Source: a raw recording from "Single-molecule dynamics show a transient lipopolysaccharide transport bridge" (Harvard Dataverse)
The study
The authors film single dye-labelled subunits (LptA, B, C, D or E) of the machine that carries lipopolysaccharide from the inner to the outer membrane of bacteria (inferred to be live Escherichia coli). Faster recordings serve tracking; slower ones, like this, serve spot lifetimes.

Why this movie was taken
It is one of several recordings of labelled LptB, the cytoplasmic ATPase of the inner-membrane complex, in cells carrying an arabinose-inducible LptC-LptA fusion protein. The file name indicates induction (concentration unknown); uninduced cells are the control. Grey is labelled LptB (inferred from strain numbers; tag and dye unknown). TIRF lights only the cell side next to the coverslip; outlines are not shown. Single panel, 30.7 µm wide, 0.080 µm per pixel after 2x enlargement. 150 frames, 0.50 s apart, 0 to 74.8 s, the start of a 200 s recording. No stimulus during filming. Smoothed, one static background subtracted, fixed contrast with the brightest objects saturated, no bleach or drift correction. Spots may vanish by bleaching, blinking or leaving the lit zone; some may be dye on the glass. Brightness and counts are not comparable between movies.

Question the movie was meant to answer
How long do individual LptB spots remain visible when the fusion is induced, and do they move or stay in place?

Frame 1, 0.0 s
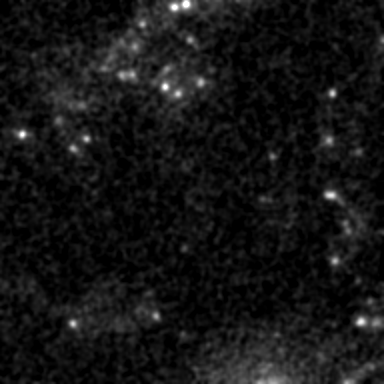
Labelled LptB marks the ATP-burning end of the lipopolysaccharide export machine. In E. coli, two LptB subunits sit on the cytoplasmic face of the inner membrane beneath LptF and LptG; ATP binding and hydrolysis drive extraction of lipopolysaccharide and its transfer to LptC. From other work, LptC's periplasmic domain passes it to LptA, which forms a bridge to LptD-LptE in the outer membrane. A complex joined to that bridge should be held nearly still, whereas an unbridged one can diffuse in the inner membrane. The induced LptC-LptA fusion covalently joins two links of this chain, so it could alter how long bridges last, provided it assembles with LptB2FG. LptB's persistence and motion would report this indirectly.

At the start, LptB appears as roughly two dozen separate spots, grouped in places and often over a faint haze, as expected if a few molecules are labelled in each cell near the glass. The haze may be faster-moving or out-of-focus LptB, or cell autofluorescence. Compact spots suggest little movement during the exposure, but one frame cannot show anchoring. The brighter ones could hold two labelled LptB subunits or neighbouring complexes, and isolated ones could be dye on the glass.

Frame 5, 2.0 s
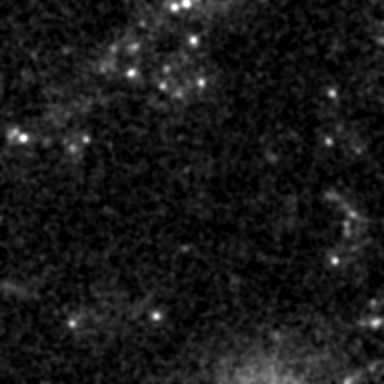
Many LptB molecules hold their positions over these 2 s, while others appear to keep moving. In other work, tagged inner-membrane proteins in E. coli diffuse at about 0.05-0.4 µm²/s (PMC4276291), so an unanchored LptB at those rates should wander some 0.6-1.8 µm in this time; a large complex could be slower. Most of the compact spots shift much less, which fits LptB2FG held by a bridge to the outer membrane, but also slow or confined diffusion, or dye stuck to the glass. Confinement alone is possible, since inner-membrane TonB stays within about 0.3 µm (PMC5147803). One bright LptB spot near the field edge creeps by roughly 0.3 µm, so a compact spot is not necessarily fixed.

Along one curved band, probably a cell outline, LptB forms faint streaks that change shape from frame to frame, as expected if unbridged complexes blur during exposure.

One member of a close LptB pair disappears between 1.0 and 1.5 s while its partner persists. Such abrupt loss suits single-dye bleaching or blinking, but release into fast diffusion would look similar. By 1.5 s another spot appears beside the creeping one, through arrival, slowing or dye recovery.

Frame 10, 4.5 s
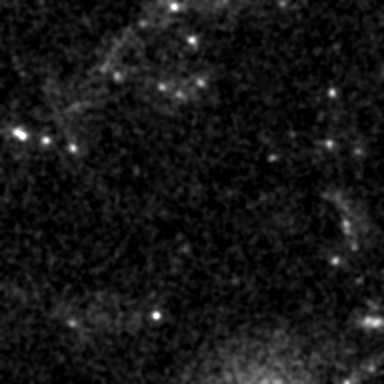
LptB continues to show two behaviours: long-held positions and brief stays. About ten LptB spots keep their places to within roughly 0.2 µm through 4.5 s, which strengthens the case for anchoring or very slow diffusion but still cannot exclude dye on the glass. Between the creeping pair and its nearest neighbour, a spot that was barely detectable at 2.0 s becomes bright by 2.5 s and then stays put. It may be an LptB complex captured by a bridge, or a dye recovering.

Other LptB spots leave. A companion on the far side of that nearest neighbour is gone by 3.0 s, and one of a bright pair disappears between 3.5 and 4.0 s. Another LptB dims at 3.0 s and is lost by 3.5 s. The spot bright at 4.0 s more than 1 µm away is probably not the same molecule: a faint spot was already near there at 3.0 s, and it lies within about 0.5 µm of the partner lost by 1.5 s, so relighting of that partner is likelier than a step.

One isolated spot dims from 2.5 to 3.5 s, then brightens again in the same place. Dye fluctuation probably explains this, so brief dimming need not mean release.

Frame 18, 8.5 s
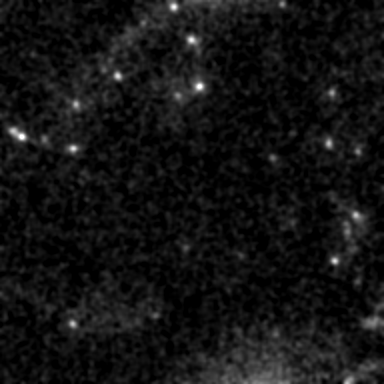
Several LptB spots appear or recover amid more diffuse signal, while others lose brightness without moving. In a patch that showed only a changing streak at 4.5 s, an LptB spot emerges faintly at 6.5 s, is compact by 8.0 s and is still in place at 8.5 s. Capture of a diffusing complex by a bridge would look like this, but a recovering dye would too. On the right-hand curved band, LptB that was compact from 2.0 to 4.0 s and lost by 4.5 s is compact again at about the same place by 6.0 s and persists, so recovery or renewed holding is likelier than a first arrival.

Dye behaviour is clearer in other spots. One LptB spot vanishes at 6.0 s and is back in the same place at 6.5 s, so blinking is likelier than release and rebinding. The spot that brightened at 2.5 s and an isolated one dim near their sites, perhaps because one of two dyes bleached. The creeping pair's outer member disappears by 5.5 s; from 7.5 s a spot appears slightly farther out, perhaps the same complex. One member of a trio is lost by about 7 s, cause unknown.

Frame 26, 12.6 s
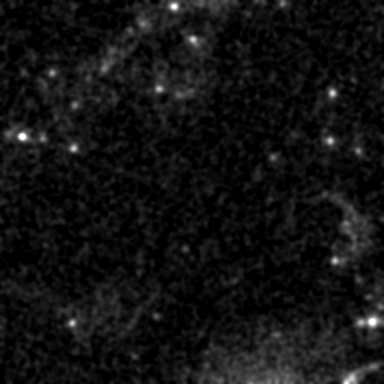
Individual LptB molecules keep changing between visible and lost while about a dozen hold their sites across these 4 s. One long-held bright spot loses its compact signal between 11.0 and 12.0 s, leaving a faint streak. Bleaching of its dye beside other mobile LptB, or release from a bridge into fast diffusion, would both look like this. The spot bright about 3 µm away at 12.6 s is a different molecule: it is already compact at 11.5 s, within about 0.2 µm of where the trio's member was lost at about 7 s, so dye recovery or reuse of that site is likely.

Another LptB, on the upper curved band, creeps about 0.4 µm while dimming, then is lost at 11.5 s; slow drift before loss suggests it was loosely held or never bridged.

In the creeping pair, the inner LptB now stays put while the outer one vanishes at 10.5 s, returns closer in at 11.0 s, lies about 1.2 µm out by 11.5-12.0 s and fades by 12.6 s. Excursions that large fit a mobile complex, mixed with possible blinking. Near the opposite edge, shifting streaks give way to a bright, compact LptB spot at 12.6 s, too briefly seen to call capture.

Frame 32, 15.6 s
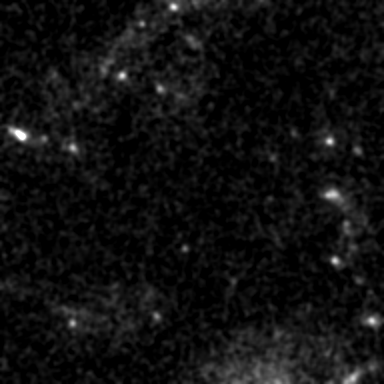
LptB keeps exchanging between held and mobile or dark states, and several sites now show reversible dye loss or brief stays. One LptB beneath the upper curved band dims at 13.6 s, nearly vanishes at 14.1 s and is bright again in the same place by 15.1 s, so blinking is likelier than unbridging and recapture. Its neighbour flashes faintly at 13.6 s, dims at 14.1 s, then stays compact within about 0.2 µm from 14.6 s. That is within about 0.2 µm of where an LptB was lost at 11.5 s, so dye recovery, or another complex using the site, is likelier than capture at a fresh place.

The creeping pair shows real motion: its outer LptB sharpens about 0.8 µm from the steady inner one at 14.6 s, then closes in until they are barely resolved at 15.6 s. Membrane diffusion explains this better than blinking alone.

Two compact LptB spots disappear within single frame intervals, by 14.1 and 15.6 s, as bleaching would do, though fast release is possible. The first had been visible since the start; the second only since 12.6 s. Another fades more slowly into a streak. On the opposite curved band, LptB concentrates at one end at 15.1 s but broadens by 15.6 s, suggesting mobile molecules rather than one firmly anchored.

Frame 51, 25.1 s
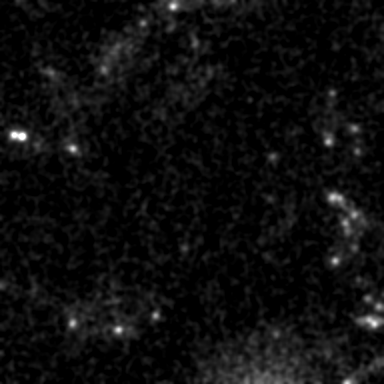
LptB keeps using the same sites, with stays of seconds between dark or mobile periods. Between the creeping pair and its neighbour, LptB brightens again by 18.6 s at about the site that brightened at 2.5 s and is strong from 19 to 23.6 s, shifting by only about 0.25 µm. It then dims and smears toward the creeping pair at 24.1-24.6 s and is lost by 25.1 s. Motion just before loss would fit release of a held complex, although a bleaching dye beside a mobile molecule could mimic it.

Under the upper band, the LptB that had steadied at 14.6 s dims by 18.6 s, flickers, is bright again at 22.1 s within about 0.3 µm and is gone by 23.6 s, a stay of about 9 s with dye fluctuation. Its neighbour, the one that blinked at 14.1 s, holds still until 18.1 s and vanishes within one frame interval, after about 3 s, as bleaching would do.

The creeping pair's outer LptB separates and closes in again beside a steady inner one, as far as about 1.1 µm away. Three LptB spots are resolved there at 16.6 s, so more than one mobile molecule may share this end. Elsewhere, a third LptB appears between two long-held ones from about 18-19 s and persists, while signal along the opposite band keeps rearranging.

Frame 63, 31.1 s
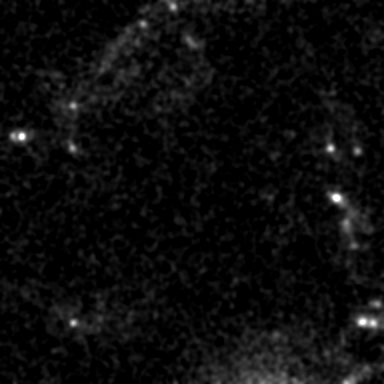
LptB thins out at several long-held sites while its signal sharpens at others. Of three fixed LptB in one row, the middle dims at 26.1 s and is lost by 26.6 s. An end one dims at 26.1 s, recovers in place and is lost only by 31.1 s, while the third persists throughout. Another LptB, at the tip of the opposite curved band, holds still through 29.1 s and is gone at 29.6 s, ending a visible stay of about 29 s within one frame interval. Loss without prior drift fits bleaching, though quick release from a bridge would look alike.

At that band's other end, LptB blurs from 27.1 to 29.1 s, then sharpens and brightens by 31.1 s, perhaps through capture, crowding or dye recovery.

Beyond the band, an LptB seems to step about 0.6 µm, but at 27.1 s both sites are lit, so two molecules are likelier. Under the upper band, LptB flashes at 30.1 s, close to the site that went dark by 23.6 s, and is gone by 31.1 s, a brief stay. The creeping pair merges around 30.1 s and separates again, with its outer LptB dimmer.

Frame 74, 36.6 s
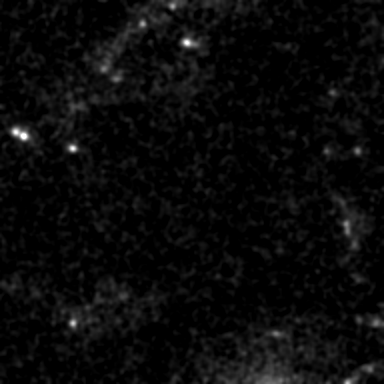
LptB again loses a compact site without clearing its surroundings. The LptB that sharpened on the opposite band by 31.1 s stays compact until 35.1 s while creeping about 0.3-0.4 µm along the band, then is gone by 35.6 s, leaving a faint streak. That visible stay of about 5 s, with drift, fits slow or loosely held LptB better than firm capture by a bridge; bleaching or release could end it.

In the creeping pair, the outer LptB cannot be resolved from 31.6 to 35.1 s, then reappears brightly by 35.6 s, about 1 µm from the inner one. It may have overlapped its partner, gone dark, or been replaced. The neighbouring site stays in place.

Under the upper band, LptB brightens, dims by 35.6 s and is bright again at 36.6 s within about 0.3 µm. At 34.6-35.1 s the brightest point lies about 0.4-0.5 µm to the side, so this may be two adjacent complexes or short hops rather than one blinking dye. A bright pair near the edge fades over several frames, faster in its inner member. Beyond the band, an LptB held since about 28 s dims sharply at 36.6 s. Meanwhile a few LptB spots, including two at the upper edge, remain in place.

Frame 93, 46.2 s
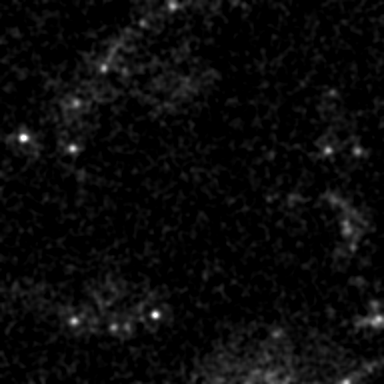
LptB returns to an old site on the lower-left cell patch and gains a lasting stay on the right-hand band. In the patch, a compact LptB spot is back by 39.2 s within about 0.1 µm of the end spot lost by 31.1 s, and it stays within about 0.2 µm through 46.2 s. Relighting of one anchored complex, or reuse of a fixed bridge, explains the shared position better than capture at a fresh place. Its brightness drops around 43-45 s and recovers without displacement, probably dye fluctuation. Two fainter LptB spots join beside it, one from about 43 s and one by 46.2 s. On the right-hand band, a second LptB sharpens about 1.5-2 µm from a long-held one by 37.1 s and keeps its site within about 0.2 µm, dimming at 46.2 s.

In the creeping pair, the outer LptB dims at 39.7 s, is lost by 40.2 s and returns only briefly at 44.7-45.7 s, while the inner one scarcely moves. Under the upper band, one LptB goes dark at 38.2 s; the spot bright at 39.7-40.2 s lies about 0.5 µm away and is then lost, so a short hop or a second complex fits better than blinking in place.

At the band's lower end, one LptB disappears by 39.2 s; its partner blurs into a streak and is compact at the same site again by 45-46 s, through rebinding, replacement or dye recovery.

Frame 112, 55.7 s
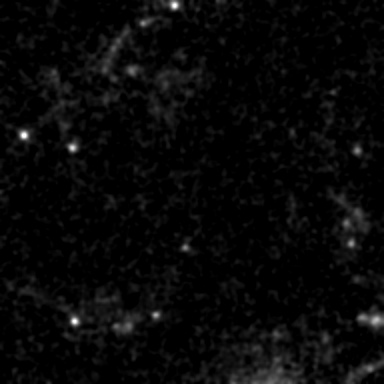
LptB thins to fewer, steadier sites on the right-hand curved band. The LptB seen there since about 37 s dims briefly at 46.2 s, is compact again by 46.7 s and keeps its place within about 0.3 µm through 55.7 s, while haze beside it keeps rearranging. Some 19 s near one place suits a bridged complex, slow diffusion or dye recovery at one site. Beside the other long-held spot on this band, an LptB that had been seen as its close partner is lost within one frame interval at 47.7 s, without drift, as bleaching would do. Both end spots of the lower-left patch also persist; the inner one dims, recovers and dims again without moving, probably dye fluctuation.

In the creeping pair, the outer LptB only flashes, brightest at 47.2 and 49.7 s, about 1.3 µm from the inner one: brief arrivals or blinking.

Under the upper band, stays are shorter. One LptB is compact from 49.2 to 53.2 s and lost by 54.2 s. A neighbour about 0.8 µm away is bright beside it at 53.2 s, so this was not one molecule stepping. Another appears by 51.2 s and fades by 54.2 s.

Losses continue in place: on the right, one of two paired LptB spots disappears between 51.2 and 52.2 s, and one in the upper-left fades gradually. Bleaching or unbridging could explain either.

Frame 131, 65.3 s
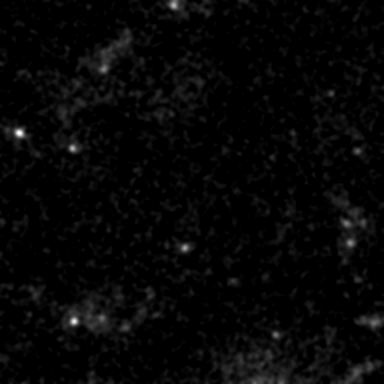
The creeping pair's inner LptB is still slowly mobile: it moves outward by about 0.4 µm, in one shift at about 58 s that partly reverses and a second at 62-65 s, while its neighbour dims and recovers without shifting. That rules out stage drift and fits slow or loosely confined diffusion rather than rigid bridging, so this LptB stays put only over shorter periods. At 63.8 s a second LptB is bright about 1 µm farther out and a fainter one inward; both are gone by 65.3 s, through brief arrival or blinking.

On the upper curved band, an LptB that had held one place since the start vanishes within one frame interval at 60.2 s, ending a visible stay of about 60 s. Such a step without drift suits bleaching of a lasting, still complex, though release is possible.

In the lower-left patch, the inner LptB fades, flares strongly in place at 62.2 s and is lost by 65.3 s, probably dye fluctuation or a second labelled subunit, while the outer end still holds its site. An isolated central spot, dark from 56.7 s, relights at the same position by 64.8 s; blinking, possibly of dye on the glass, is likeliest.

On the right-hand band, two compact LptB spots persist beside shifting haze, supporting long stays there.

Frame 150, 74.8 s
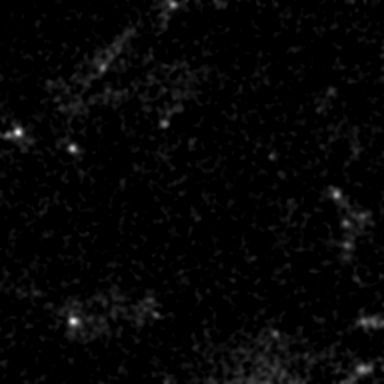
By the end, LptB still divides between sites held far longer than they drift and complexes that wander or last seconds. The lower-left outer LptB, the upper-edge one and the creeping pair's neighbour stay within about 0.2 µm, consistent with bridging, very slow diffusion or, for any off cells, dye on the glass. Another still LptB, beyond the right-hand band, falls to faint signal at 68.8-69.3 s after being visible since the start. The lower-left inner LptB relights once more in place at 68.8 s and flickers.

The creeping pair's outer LptB is visible again from 67.3 s, about 0.8 µm from its now nearly still partner. It shifts sideways by about 0.5 µm and dims by 74.8 s, which looks like confined motion. On the right-hand band, streaking LptB sharpens at the upper tip at 68.8 s, weakens at 73.3-74.3 s and is compact again at 74.8 s, with about 0.4 µm of jitter; capture, crowding or dye recovery could do this.

The upper band's LptB flares at 71.8 s and dims in place, probably dye fluctuation or a second subunit. The isolated central spot is lost by 71.8 s. These stays cannot be credited to the fusion from this movie alone.

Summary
Two LptB subunits power each inner-membrane complex that passes lipopolysaccharide toward LptC, LptA and the outer membrane (known from other work). A bridged complex should be held nearly still, while an unbridged one can diffuse.

LptB showed a range of behaviour. At 0 s it formed roughly two dozen spots over haze. A few, including the creeping pair's neighbour, the upper-edge spot and the lower-left outer spot, stayed visible in every frame for 75 s within about 0.2 µm. Others stayed for seconds to about a minute, often vanishing within one frame interval, or moved. The creeping pair's members closed in by 15.6 s and separated again, and its inner member, visible throughout, moved about 0.4 µm between 57 and 65 s while its neighbour stayed still. Faint LptB kept rearranging along the curved bands.

Blinking in place was common (6.0-6.5 s, 14.1-15.1 s), and several apparent arrivals were old sites relighting, as in the lower-left patch at 39.2 s. By 74.8 s spots and haze were fewer and dimmer, as bleaching would cause.

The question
The movie answers partly. With the fusion induced, visible stays ranged from under 1 s to the full 75 s. Examples are about 3 s and 9 s for two neighbours under the upper band (lost by 18.6 and 23.6 s), about 5 s on the opposite band (until 35.1 s), and about 29 and 60 s for two still spots lost at 29.6 and 60.2 s. Many compact spots stayed in place. Some crept (2.0, 35.1, 65.3 s), and streaks suggest faster motion.

These are visibility times, not bridge lifetimes: bleaching, blinking and dye on the glass are not separated, and the longest stays are cut off at both ends. Two uninduced recordings also hold many spots that stay still for the whole 75 s. Linked the same way, the median visible stay was about 2.5-3.5 s in them and 3-6 s in three induced recordings, this one included. With so few recordings, and crowding and contrast that differ, that small gap cannot be credited to the fusion; long, still stays clearly do not require its induction.

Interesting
1. LptB relights at the same sites, such as near the creeping pair (2.5 and 18.6 s), at the lower-left patch's inner end (0, 39.2, 62.2 and 68.8 s) and at the upper band's lower end (0, 25.1, 46.2 and 74.8 s). Fixed outer-membrane bridges could be reused by successive complexes, or one complex could be blinking. Confidence is high for recurrence, low for reuse. Two-colour imaging of LptD with LptB, with fixed cells as a blinking control, would test this.

2. The creeping pair's LptB stays within about 1.3 µm throughout, while its neighbour is still. This could be confinement at a cell end, or a loose or intermittent attachment; inner-membrane TonB is confined even without its outer-membrane partner's ligand (PMC5147803). Confidence is moderate for real motion, low for cause. Faster tracking with cell outlines and an LptB that cannot join LptFG would help.

3. Some LptB flares or dims without leaving (62.2, 71.8 s). This could be two labelled subunits in one complex, a second complex arriving, or dye fluctuation. Confidence is low. Counting bleaching steps in unsmoothed data, against a single-dye standard, would discriminate.

